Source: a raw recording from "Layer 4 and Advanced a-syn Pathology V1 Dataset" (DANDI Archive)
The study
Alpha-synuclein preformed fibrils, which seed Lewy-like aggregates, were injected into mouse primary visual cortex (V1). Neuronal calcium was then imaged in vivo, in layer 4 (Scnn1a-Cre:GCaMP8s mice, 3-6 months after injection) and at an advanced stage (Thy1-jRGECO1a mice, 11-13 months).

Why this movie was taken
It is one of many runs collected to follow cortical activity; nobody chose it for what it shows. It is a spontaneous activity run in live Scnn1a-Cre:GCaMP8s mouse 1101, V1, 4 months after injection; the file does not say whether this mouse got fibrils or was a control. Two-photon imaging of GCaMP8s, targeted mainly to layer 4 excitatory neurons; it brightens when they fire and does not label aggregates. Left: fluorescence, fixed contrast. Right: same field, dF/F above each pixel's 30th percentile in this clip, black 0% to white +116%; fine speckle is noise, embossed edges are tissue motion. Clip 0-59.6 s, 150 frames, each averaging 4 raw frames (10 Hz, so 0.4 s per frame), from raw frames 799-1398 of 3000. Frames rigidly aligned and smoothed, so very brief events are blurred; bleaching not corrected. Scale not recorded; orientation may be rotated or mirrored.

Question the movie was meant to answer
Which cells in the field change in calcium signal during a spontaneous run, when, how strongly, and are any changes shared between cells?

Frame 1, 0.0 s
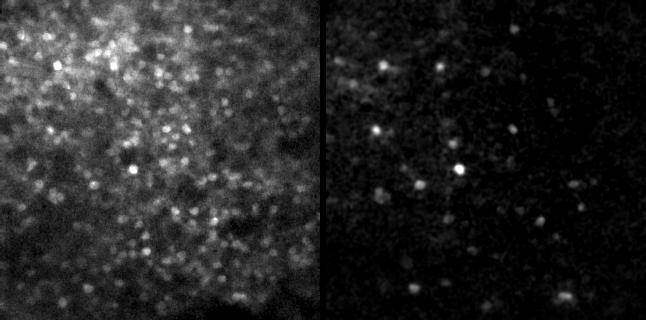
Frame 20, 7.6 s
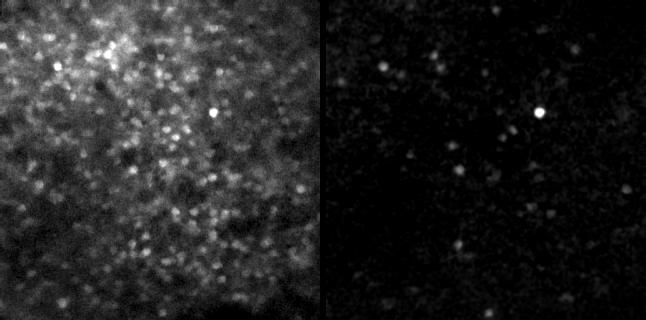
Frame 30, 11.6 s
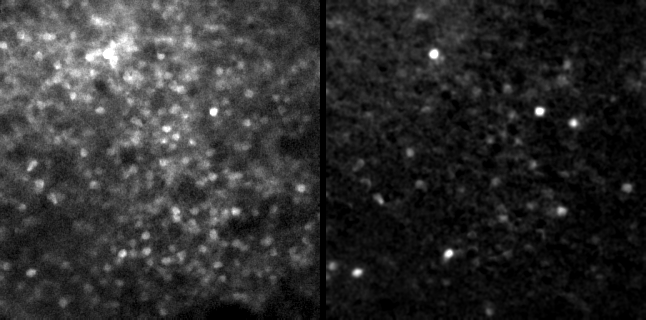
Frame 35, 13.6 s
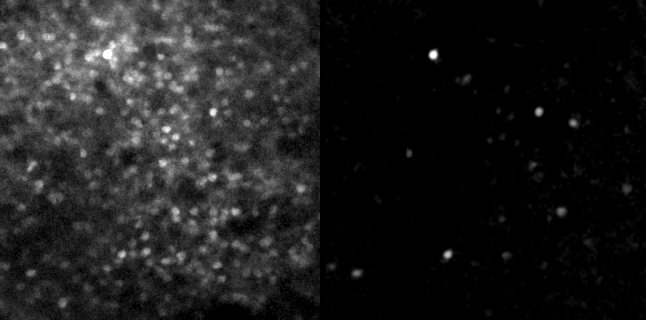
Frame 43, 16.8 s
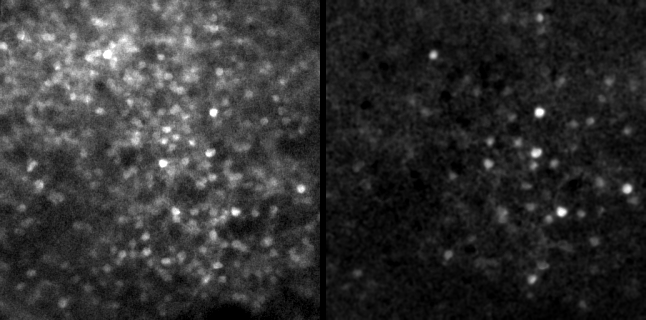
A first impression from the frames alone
Two neuronal sets seem to alternate over tens of seconds instead of the field passing through ever-new sets. Seen: four set A positions are raised at about 0-7.6 s, mostly low from about 9 to 27 s, and raised together again from about 32-33 s to 44-45 s, despite different peak times. The central neuron returns already at 28 s. The central cells of set B come on at about 14-27 s and return from 44.4 s to about 54 s, more weakly. This qualifies my earlier note that the central cell returned with mostly different companions: at 33-36 s several companions are those of the first seconds. Inference: a slow network or arousal state may select which subset can fire, with bursts individually timed inside each epoch. The main rival is slow axial drift bringing two depths in and out of focus. Only about one and a half cycles are visible, and I picked the cells after seeing them.

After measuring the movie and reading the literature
One slow activity episode, not two alternating sets
A few hand-picked nerve cells in a resting mouse's visual cortex light up, go quiet and light up again together, but only 2 of 23 other early-active cells do the same; what the minute does show is one shared brightening in which 45 of 102 other active cells take part.

First, what could not be tested: whether the slow pattern follows focal depth, pupil or running, and whether it recurs over the full 3000 frames. Only a 60 s excerpt is available, with no z-stack or behaviour.

In this minute of resting activity in mouse V1, mainly layer 4 neurons, the first reader saw two groups taking turns. Four named set A cells are up at 0-7.6 s, near zero at 14-27 s and up again from about 33 s, and set B fills the gap. Set B's return at 44-54 s is weak: two of six candidates jump at 44.4 s and three stay near baseline. Two set A cells outlast the claimed switch.

The wider claim fails among the cells nobody picked. Of 23 unnamed cells active early, 2 are active at 33-44 s, no more than chance, although a planted return of 6 would be found 94% of the time. Even including the named cells, 5 A-like cells among 113 are not clearly above the 2.4 that shifted traces give (p=0.08).

What stands is one shared episode: 45 of 102 unnamed active cells are on at 15-26 s, against 17 expected (p=0.0005), with neuropil brightening at centre-right. The cells before and after it are largely different, closer to the 'ever-new sets' reading.

Some measurements pull the other way. The early and later A epochs resemble each other more than shifts give (0.17 vs -0.28); much of this is shared absence of B, but not all. B cells may partly return at 54-60 s.

The cause is open. Drift is favoured by weak cells, neuropil patches and dark spots carrying the same axis. It is opposed by unchanged sharpness, by patterns on the way in not being revisited on the way out, by half the bright somata barely changing while the central cell loses about 70% of its excess, and by abrupt jumps in some cells. I judge drift less likely than calcium activity, not excluded. Averaging four frames cannot make plateaus of tens of seconds.

Elsewhere, 0 of 3 other spontaneous movies show a returning pattern, while 2 of 3 show a concentrated episode. In an overlapping grating run a month later the matched B cells split, though stimulation confounds that.

Slow shared components with opposed cells are established in mouse cortex, V1 included, and linked there to arousal (PMC6458908); that link is untested here. Nothing new is established: the result is ordinary.

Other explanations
1. Slow axial drift: about 0.17 as main cause; a contribution is not excluded and cannot be tested without a z-stack. For: neuropil patches follow the axis (0.95; 0.98 more than 14 px from active cells); weak ROIs too (A1-A2 similarity 0.14 vs -0.31), and inactive ROIs repeat the A/B change (r=0.46, active 0.53); 'static' pixels 0.986 between A epochs, 0.972 A to B; dark spots rms r 0.37 vs surrogate 97.5% 0.30, median change 3.5%, maximum 19% of dip depth; typical soma contrast changes 16% between A and B vs 7% within B; set A's up-right and upper-central cells rise and fall smoothly. Against: sharpness does not follow the axis (r=0.006; it drifts up 3% over the clip); patterns of 9-13.6 s are not revisited at 27-33 s (7 cells reach 5-30% of peak); half of bright somata change excess contrast by <20% while the central cell loses about 70%; one vessel clear of active cells stays at 0.428-0.439 of its surround; some cells (x213,y111; bottom of pair; second right neighbour) jump within 0.4-0.8 s. Rise-skewed kinetics do NOT help: 80% of active but also 82% of inactive ROIs show them.
2. Lateral motion or flicker: about 0.03. Global slow shift r=0.09, 0.16; but tile shifts of about 0.03 px correlate with the axis up to |0.9| (tiny, and bright cells can bias them), and a shift-linked fast component has inactive-ROI loadings at 0.4 with the A-B change. Realignment left the statistics unchanged. Flicker loading vs A-B r=0.03.
3. Two-state switch selecting subsets: about 0.1. Needs recurrence of unnamed cells; 2 of 23 found.
4. Chance among slow traces with no shared event: rejected (45 vs 17.2 cells, p=0.0005). Chance plus selection does suffice for the A-like cells (5 vs 2.4, p=0.08).

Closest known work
Nearest: PMC6458908 (Okun 2019, passages read): at tens of seconds many mouse cortical neurons are anticorrelated with the population rate, with two populations oppositely coupled to pupil; it cites the same in V1. Same: slow shared component, opposed cells. Differs: electrophysiology, long recordings, pupil measured. Left as new here: nothing established; L4 two-photon is only a new setting.
PMC5766587 (Kodama 2018, passages read): two anticorrelated ensembles at slow timescales in isolated mouse S1. Differs: slice, superficial vs deep layers rather than cells in one plane.
PMC8376248 (passages read): recurring ensembles in spontaneous L2/3 activity of awake mouse V1. Differs: long sessions, not alternating.
PMC8643497 (passages read): fibril mice, S1 L2/3; more spontaneous activity, greater synchrony during whisking. Differs: no slow alternation.
PMC7318612 (abstract seen only): z-motion artefacts and a correction; bears on rival 1.

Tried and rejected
- Corrected on review: the B-B2 Fisher deficit (1 of 45 vs 14 of 57, p=0.001) is not avoidance; shifts expect 0.7 cells. Derivative skew dropped as evidence against drift.
- Lateral shift and flicker as main cause.
- Local tilt: no neighbour correlation of axis loading (-0.07 to 0.06), though coarse neuropil varies by region.
- Static-pixel similarity as a drift test: not decisive; out-of-focus active cells contaminate it.
- Same-field test: rec_16238861 (same mouse, a month later, gratings) overlaps (offset 86,104 px, r=0.49). Of three well-matched B cells B2 and B4 covary (0.85) but B3 does not (-0.15, -0.31); the central A cell is almost silent. Stimulus drive makes this only suggestive. A first pass without local offsets was discarded.
- rec_16238859 could not be registered to this field (peak r 0.09).
- Display and excerpt: 4-frame averaging (0.4 s) cannot create tens-of-seconds plateaus; no repeated frames, 0.1% of pixels saturated, which flattens the brightest tops. Cells were measured from the left fluorescence panel with my own baseline, so the 30th-percentile dF/F display is not the cause. The 60 s excerpt is a real limit: it can make slow independent traces look like one and a half cycles.
- Full 3000 frames, z-stack and behaviour were not available.

